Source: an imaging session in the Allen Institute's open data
# In a resting mouse, gratings turn visual cortex down and make it ring at five hertz

A moving, high-contrast pattern ought to raise activity in primary visual cortex. In this mouse, as long as it sat still, the pattern did the opposite. The upper layers were busiest in front of a blank grey screen. A grating excited a few percent of the neurons strongly, lowered the population as a whole, and on nearly half of the trials set it pulsing in unison about five times a second. When the mouse ran, the pulsing vanished and slow gratings raised activity in the textbook way. Through all of this, the tuned neurons reported the direction of motion almost without error.

## The circuit and the experiment

Primary visual cortex receives the thalamic relay from the eye mainly in layer 4, which drives layers 2 and 3 above it. Layer 1, at the surface, holds a scattering of inhibitory neurons. Most cells below it are excitatory, and local inhibition decides which of them get to answer a stimulus. Arousal and locomotion change both the thalamic input and that inhibition.

The Allen Institute imaged this circuit for 63 minutes in a six-month-old male mouse, head-fixed on a running disc. The calcium indicator jGCaMP8s was expressed in excitatory and inhibitory neurons alike and tethered to ribosomes, which concentrates it in cell bodies. Eight planes, each 400 µm wide and 41 to 323 µm deep, held 2,418 neurons after likely duplicates were removed. They run from layer 1 to what is probably upper layer 4. Each cell was sampled 9.5 times a second, but pairs of planes were visited in turn, so activity shared across the column can be followed four times faster. These fast traces omit the top two planes and sit about a point above the mean of all cells on grey.

The mouse had no task. It saw 1,090 gratings drifting in eight directions, each for two seconds with one second of grey between. Some blocks varied contrast from 5 to 80% at a drift rate of 1 Hz. Others varied drift rate from 1 to 15 Hz at 80% contrast. Thirty blank trials were mixed in, and six minutes of grey divided the two halves of the session. The mouse ran 23% of the time, in bouts spread over the hour.

Activity is given as ΔF/F, the percentage rise of fluorescence above a cell's baseline, and differences are given in points on that scale. All measurements come from this one session. Other studies are named where they are used.

## A rhythm that needs both a stimulus and a resting animal

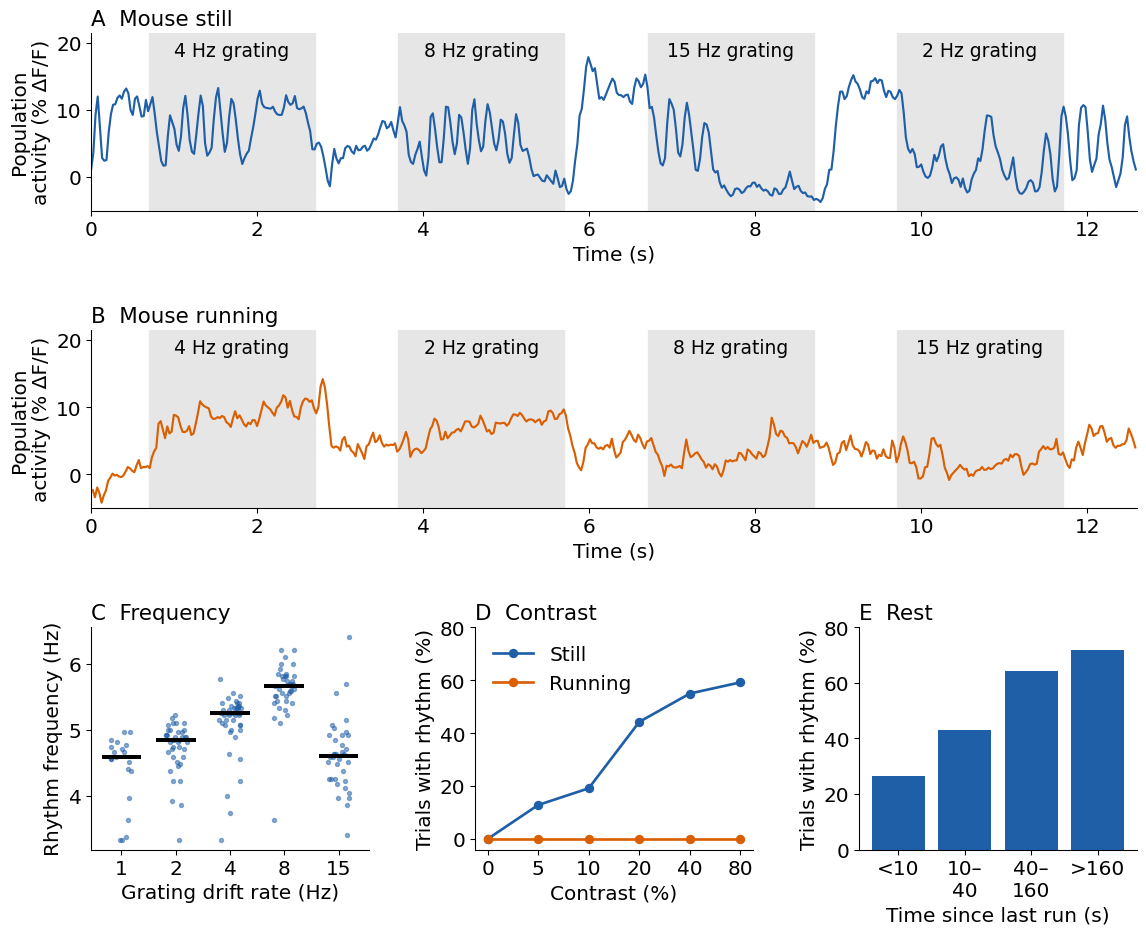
In the still mouse, the population broke into a rhythm near 5 Hz during 327 of 710 gratings, or 46% (panel A). It did so during none of 273 gratings seen while running (panel B). A bout here means at least 0.6 seconds of swings larger than five points from crest to trough. Looser or stricter size limits give 34 to 53% at rest and under 1% in running. The typical bout lasted one second, and half of all bouts began within 0.3 seconds of grating onset.

Rest alone was not enough. The rhythm appeared in none of 21 blank trials at rest and in only one of 111 still two-second stretches of the long grey period. Its likelihood rose with contrast, from 13% of trials at the faintest to 59% at the strongest (panel D). It also grew as rest went on. Gratings of at least 20% contrast evoked it on 26% of trials within ten seconds of a run, and on 72% beyond 160 seconds, which only two rests reached (panel E). The cortex therefore kept changing state long after the legs had stopped. Context seems to matter too: the same slow, strong grating evoked the rhythm on 59% of trials in the contrast blocks but only 34% when mixed with faster gratings.

The rhythm looks more like repeated interruption than added excitation. Its crests, at 10% ΔF/F, only regained the level that the population held steadily on grey. Its troughs fell to 1%.

Visual cortex in awake mice is known to produce visually evoked 3–5 Hz swings of membrane potential (Einstein and colleagues, 2017). These have been tied to the loop between cortex and thalamus (Nestvogel and McCormick, 2022), although their origin is disputed (see White and colleagues, 2026). This is probably the same phenomenon. A plausible mechanism is that falling arousal lets thalamic cells hyperpolarize, so that a visual jolt starts cycles of inhibition and rebound firing. Familiar stimuli also promote 5 Hz oscillations (Gao, Lim and Chubykin, 2021). Here, among trials at least 40 seconds after a run, the rhythm rose from 50% in the first contrast block to 82% in the second, which held a much longer rest, but only from 63 to 67% between the drift-rate blocks. Familiarity and growing drowsiness could each explain that.

## The whole column keeps one beat, and the stimulus adjusts it

The rhythm did not copy the grating's frequency, but it was not indifferent to it. Gratings drifting at 1, 2, 4 and 8 Hz produced median rhythms of 4.6, 4.9, 5.3 and 5.7 Hz (panel C above). At 15 Hz the rhythm dropped back to 4.6 Hz. Each of these values repeated to within 0.2 Hz between the two halves of the session. Contrast, which strongly affected whether the rhythm occurred, moved its frequency by only about 0.2 Hz.

Fast gratings also cut the rhythm short. Late in an 8 or 15 Hz grating it was present on only 8% of trials, against 27% at 1 Hz and 48% at 2 Hz in the same blocks. With slow gratings it often rang on into the grey that followed.

Nearly every neuron took part, though not necessarily on every cycle. Over hundreds of bouts, 98% were locked to the beat measured in planes scanned at other moments, and none of these ran in opposite phase. All eight depths peaked within about 20 milliseconds of each other, a tenth of a cycle. The swing was about twice as large at 243 µm as at 81 µm.

Such unanimity raises the suspicion of stray fluorescence or brain movement. However, cell bodies swung almost twice as much as the tissue around them, and 84% stayed locked when that surrounding signal was subtracted in full. Bright non-cellular specks in layer 1, which movement should make flicker, swung hardly more than their surroundings. The rhythm was also absent during running, when the brain moves most.

The circuit behaves like an oscillator with a period of its own, which an eightfold change of input rate shifts by less than a quarter. One guess is that faster gratings deliver the next volley sooner after each pause, until at 15 Hz the input is too fast to pace it.

## Gratings suppress more neurons than they excite, until the mouse runs

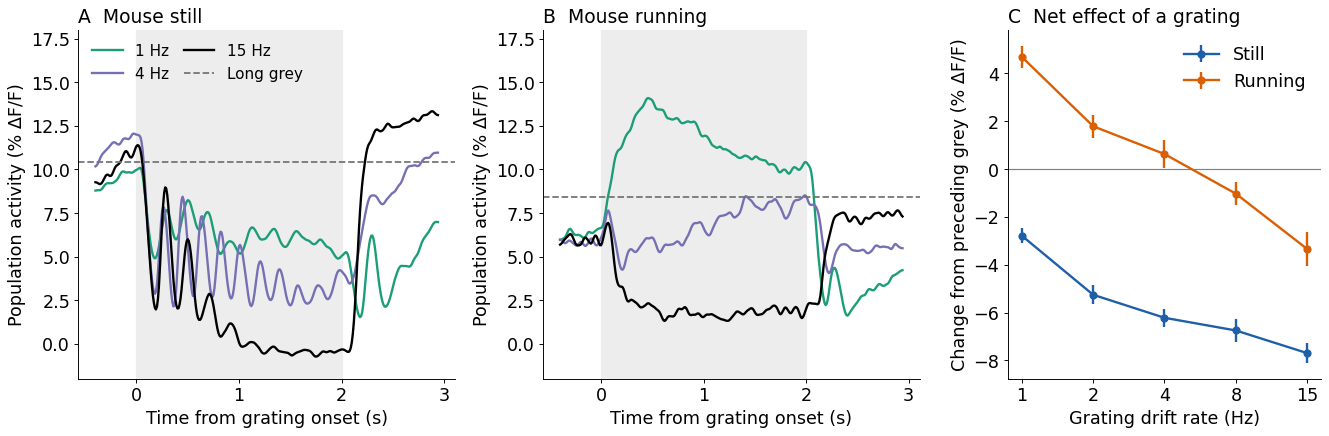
At rest, strong gratings lowered mean activity at every drift rate, and faster ones lowered it more (panels A and C). Averaged over directions, a 1 Hz grating significantly suppressed 44% of neurons and excited 18%. A 15 Hz grating suppressed 77% and excited 7%. Late in that fast grating, mean activity had fallen from 9.3% to 0.1% ΔF/F, and 71% of neurons sat below their grey-screen level for all eight directions. Zero on this scale is a fluorescence baseline and does not prove silence.

At 15 Hz the fall was half complete 0.12 seconds after onset, and the recovery half complete 0.17 seconds after the grating ended. That is too quick for changes in blood flow. Activity then overshot to about 12%, whereas after a 1 Hz grating it lingered near 6%. These after-effects roughly cancelled, so the grey between gratings averaged almost the same level as the long grey period and the blank trials. The suppression showed in raw fluorescence and on trials without the rhythm. With the surrounding signal fully subtracted, the 15 Hz grating still suppressed 61% of neurons.

Running reversed the outcome for slow gratings (panel B). The 1 Hz grating that lowered the population by 2.8 points at rest now raised it by 4.7, exciting 52% of neurons and suppressing 10%. About two fifths of this reversal came from lower activity between gratings, and the rest from higher activity during them. Running did not simply add activity: on the long grey screen the mean was 8.0% in running and 9.3% at rest. Only 1 Hz gratings lifted the population above that running level, by 2.5 points at the highest contrast. Running also failed to rescue the fastest grating, which still lowered the population by 3.3 points.

The likely reading is that a large grating recruits broad inhibition along with narrow excitation. Most driven neurons prefer slow motion, so a fast grating gives them the inhibition with little of the excitation. Running shifts the balance towards excitation. Reduced thalamic drive could produce the same picture, and calcium in cell bodies cannot distinguish the two.

## A small minority carries the picture through the rhythm

Above this lowered background stood a few strongly driven cells. At rest, a given 1 Hz grating raised 2.6% of neurons by an average of more than 20 points over their grey level, and a 15 Hz grating raised 2.2%. The top twentieth of neurons supplied 58% of the summed increase at 1 Hz and 85% at 15 Hz, against about 40% for chance fluctuations on blank trials. On grey, large events were spread more widely. The median neuron produced two a minute, peaking near 80% ΔF/F and about half a second wide, and the most active tenth of cells supplied a third of them.

Running roughly doubled the signal. The hundred neurons best tuned to each grating, chosen from the other half of the session, responded with 19 points at rest and 42 in running. At rest their response was about 14% smaller on trials with the rhythm. This cost was not general: it was nearly 30% for 1 Hz gratings and absent at 4 and 8 Hz. During bouts, driven neurons swung between 39% ΔF/F at crests and 19% at troughs for their preferred direction, but between 8% and 1% for the orthogonal one.

Their message therefore survived. Population patterns from one half of the session identified direction in the other half on 1,084 of 1,090 trials, where chance is one in eight. That includes all 327 trials with the rhythm, and 97% of trials at just 5% contrast. Even random sets of a hundred neurons did no worse with the rhythm than without it.

This goes against the idea that the rhythm disconnects cortex from the eye. It seems to move cells up and down together while the best-driven ones stay on top. Even the troughs alone gave the right direction 97% of the time, although lingering calcium could hide brief gaps in firing. Whether the mouse perceived the gratings equally well is unknown.

## Neurons for fast motion gather in a band

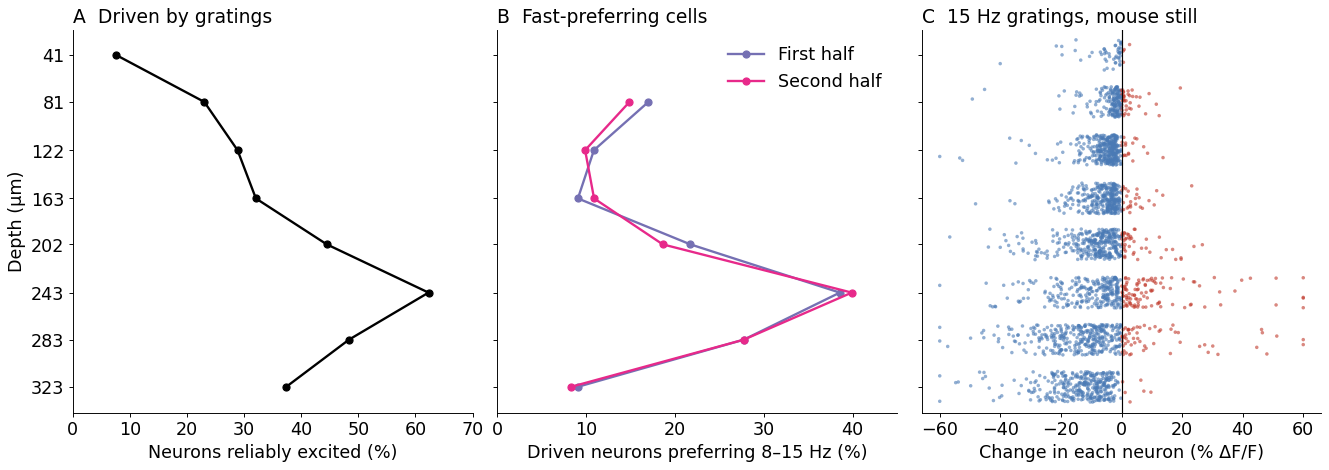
Forty percent of neurons were reliably driven, meaning that their tuning repeated across both halves of the session and their preferred grating raised them by more than ten points. Just over half of these preferred the slowest drift, and 23% preferred 8 or 15 Hz. The driven share rose from 8% in layer 1 to 62% at 243 µm, then fell to 37% at the deepest plane (panel A). A rise with depth is known (O'Herron and colleagues, 2020), and the final fall may partly reflect dimmer images.

The fast-preferring cells were the surprise. They made up 9 to 12% of driven neurons at 122 and 163 µm, 39% at 243 µm, 29% at 283 µm, and only 9% again at 323 µm. The two peak planes held 31% of all neurons but 65% of the fast-preferring ones. The profile was nearly identical in the two halves of the session (panel B), among cells of similar noise level, and with the surrounding signal subtracted. These cells formed no broad patches within a plane.

At rest, fast gratings excited 22% of the neurons at 243 µm and just 1% of those 80 µm deeper (panel C shows the 15 Hz case, clipped at 60 points). Running softened this difference, to 28% against 12%. Much of the signal for fast motion thus came from a sheet roughly 100 µm thick, probably at the bottom of layer 3.

The band may receive its own fast thalamic input, or contain a distinct excitatory type. Both ideas are guesses. Only one plane lay beneath the band, so fast cells deeper in layer 4 could also feed it, and the layer boundaries were not confirmed anatomically.

## In layer 1, cells that follow running are turned down by contrast

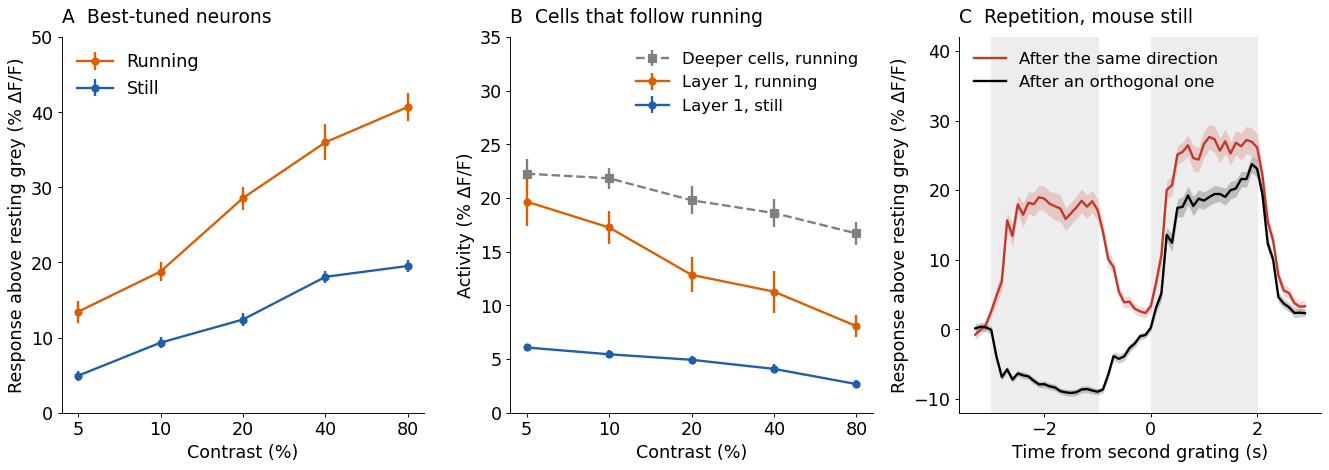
The best-tuned neurons grew more active with both contrast and running (panel A). A small superficial group combined the two differently (panel B). On the long grey screen, 13 cells in layer 1 followed running speed, with correlations above 0.3. They formed about a quarter of that layer, against 6% in the planes below.

On grey, running raised these cells from 10 to 28% ΔF/F. During running they held 20% for the faintest grating, but fell to 8% at the highest contrast and below 1% when the grating drifted at 15 Hz. Strong gratings drifting at 2 Hz or faster significantly suppressed 11 of the 13. The difference from deeper running-related cells was one of degree. More than half of those were suppressed too, but rising contrast lowered them only from 22 to 17%.

Inhibitory neurons that express the peptide VIP are known to be active in locomotion and suppressed by high contrast (Millman and colleagues, 2020). Position and behaviour suggest that the layer 1 cells are VIP or other interneurons, though nothing here identifies them. VIP cells can release excitatory neurons from inhibition, but this group seems better placed to boost faint patterns than strong ones. Running added 14 points to it at the lowest contrast and only 5 at the highest, where the tuned cells gained most in absolute terms. Other work has likewise found that simple disinhibition fails to explain the effects of running during visual stimulation (Dipoppa and colleagues, 2018).

## Repetition does not weaken the response

The tuned neurons showed little sign of fatigue from trial to trial or over the hour. Their response at rest was 19 points in both halves of the session, and in running it was 41 and then 43. Of 817 neurons with a strong response in the first drift-rate block, 80% preferred the same orientation about half an hour later. Within a grating their signal grew from 21 points early on to 30 late, but accumulating calcium could conceal a fall in firing over those two seconds.

When chance repeated a direction on consecutive trials, the second response was 21% larger than after a different orientation, a gain of 5.4 ± 1.1 points over 69 repeats (panel C). The gain appeared at rest and in running, and in both halves of the session. It was somewhat smaller after the opposite direction and was gone one trial later.

Leftover calcium explains part of this. The cells began the second grating 3.8 points higher, but when an orthogonal grating followed, that residue added only 1.4 points to the response. Lingering depolarization or synaptic facilitation among similarly tuned neurons could supply the remainder. So could an indicator that brightens more steeply when some calcium is already present, or slow recovery from the suppression that other orientations impose. The absence of net adaptation is therefore firmer than the evidence for true facilitation.

## What remains open

No pupil or eye measurements were available, so arousal is inferred from running and the time since running. Small movements and changes of gaze went unobserved, although the accurate direction signal shows that the eye was seeing during the rhythm. Cell types, thalamic activity and the mouse's earlier experience of gratings are unknown. One animal cannot show whether so strong a rhythm, or the band of fast cells, is typical of mice or of this indicator line. In this cortex, the same grating could lower or raise total activity depending on what the animal was doing, while the neurons tuned to it went on signalling its direction.

